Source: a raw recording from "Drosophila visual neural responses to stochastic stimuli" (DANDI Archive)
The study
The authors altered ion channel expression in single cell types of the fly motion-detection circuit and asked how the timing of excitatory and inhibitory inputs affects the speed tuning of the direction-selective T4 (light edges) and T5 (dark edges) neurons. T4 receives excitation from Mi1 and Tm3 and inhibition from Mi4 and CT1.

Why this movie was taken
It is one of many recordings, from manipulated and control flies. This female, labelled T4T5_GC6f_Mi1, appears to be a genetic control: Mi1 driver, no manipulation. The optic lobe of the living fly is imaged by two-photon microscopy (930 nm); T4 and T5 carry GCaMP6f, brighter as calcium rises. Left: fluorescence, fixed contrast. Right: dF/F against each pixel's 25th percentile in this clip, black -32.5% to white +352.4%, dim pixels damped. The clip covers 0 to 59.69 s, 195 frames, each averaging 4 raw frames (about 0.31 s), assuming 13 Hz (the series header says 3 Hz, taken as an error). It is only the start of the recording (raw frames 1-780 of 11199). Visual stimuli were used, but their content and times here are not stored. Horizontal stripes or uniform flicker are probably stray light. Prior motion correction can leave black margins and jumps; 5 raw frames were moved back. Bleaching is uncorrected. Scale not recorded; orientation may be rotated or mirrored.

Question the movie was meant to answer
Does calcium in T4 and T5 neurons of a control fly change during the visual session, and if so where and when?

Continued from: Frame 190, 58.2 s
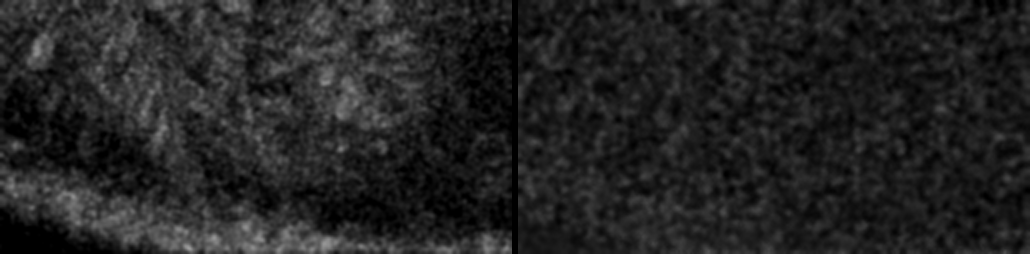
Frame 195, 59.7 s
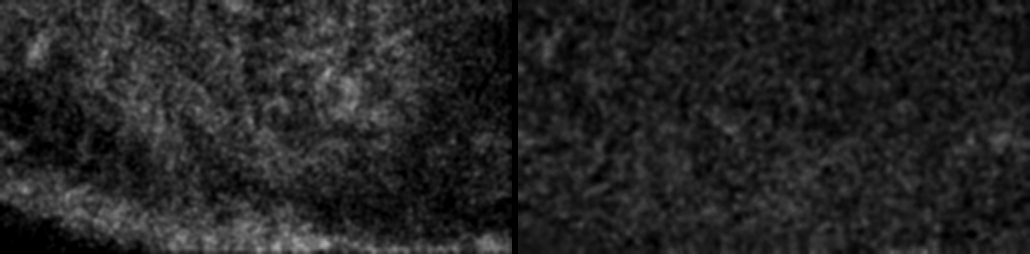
T4 and T5 stay at rest until the last 0.6 s, when a further response may be starting. A faint spot in the dim region beyond the brighter patch, and a weak haze in the gap, rise slightly in the last two frames. The tissue is shifting, so movement could contribute, but this arrangement resembles the one just before the first sweep, at 11.4 s, more closely than any resting frame does. Another control fly also starts a new response at 59.4 s. The clip ends before calcium rises clearly anywhere.

Over the minute, calcium in this probable control fly did change: two strong sweeps, at about 12-15 s and 32.5-35 s, crossed the same columns in opposite directions, and a few weaker local rises did not travel. Each decayed back to baseline, so the cells recover fully between bouts of excitation. The reversal fits motion presented both ways across the same part of the visual field, but without stimulus times, neither direction selectivity nor separate T4 and T5 contributions can be tested here.

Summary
T4 and T5 dendrites compare differently timed excitation and inhibition. Depolarization opens calcium channels, and GCaMP6f reports the entry in dendrites, axons and lobula plate terminals, which keep the map of visual space. The neurons rested until about 11.4 s. At 11.7 s a strand and a short streak took up calcium, and a wave crossed neighbouring columns until about 14.8 s, in the probable dendritic band, axons and terminals together, moving away from the brighter resting patch. A second wave, from 32.6 to 35.1 s, crossed the same columns toward the patch: the terminals and streak active early in the first wave came last in the second. Weak local rises came at 24.9-27.1 s in the patch and 36.9-39.7 s in other neurites, and a longer one from 47.4 to about 52 s in the patch again. The cells returned to rest each time; a faint rise in the last 0.6 s may be the start of another response.

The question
Yes, calcium changes, but the movie answers the question only partly. The change itself is clear: 0.0 and 30.2 s show rest, 13.5 s shows strong activity in the band and two strand groups, 34.5 s shows the second wave weakening as it reaches the patch, and 57.8 s shows rest again. The two waves occurred at 11.7-14.8 s and 32.6-35.1 s. Two other control flies also respond at about 11-14, 23-26, 33-35 and 45-48 s, with the direction of spread reversed between the first and third. This suggests a shared visual program, so the responses are probably driven by it. Without stored stimulus times I still cannot name the motion, measure direction selectivity or separate T4 from T5. One fly without a manipulated partner cannot test the effect of input timing.

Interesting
1. The waves ran in opposite directions through overlapping columns, of which I am confident. The band responded strongly to both, but the terminals at the patch's border responded about four times more to the first. This could be motion presented both ways, with those terminals in a layer preferring the first direction; my confidence in that is moderate. Aligning the recording to stimulus records and imaging subtype-specific drivers would test it.

2. Two strand groups, one near the band and one far from it, were active together in both waves. They could be two lobula plate layers, or bundles of axons of the same cells, since T4 fibres cross the second chiasm in bundles that carry several columns (PMC6797552). My confidence is low. A layer marker with moving edges in four directions would separate these.

3. The centre of the brighter patch responded near 25.5 s and at 47-52 s but hardly at all in either wave, while most of the band did the reverse. In another control fly the band likewise responds at about 12 and 34 s but not at 24 or 46 s. One explanation is that light edges drove T4 in the waves and dark edges drove T5 in between. This is a guess; refocusing may add to the local rises. Light and dark edges shown separately, with drivers for T4 or T5 alone, would test it.

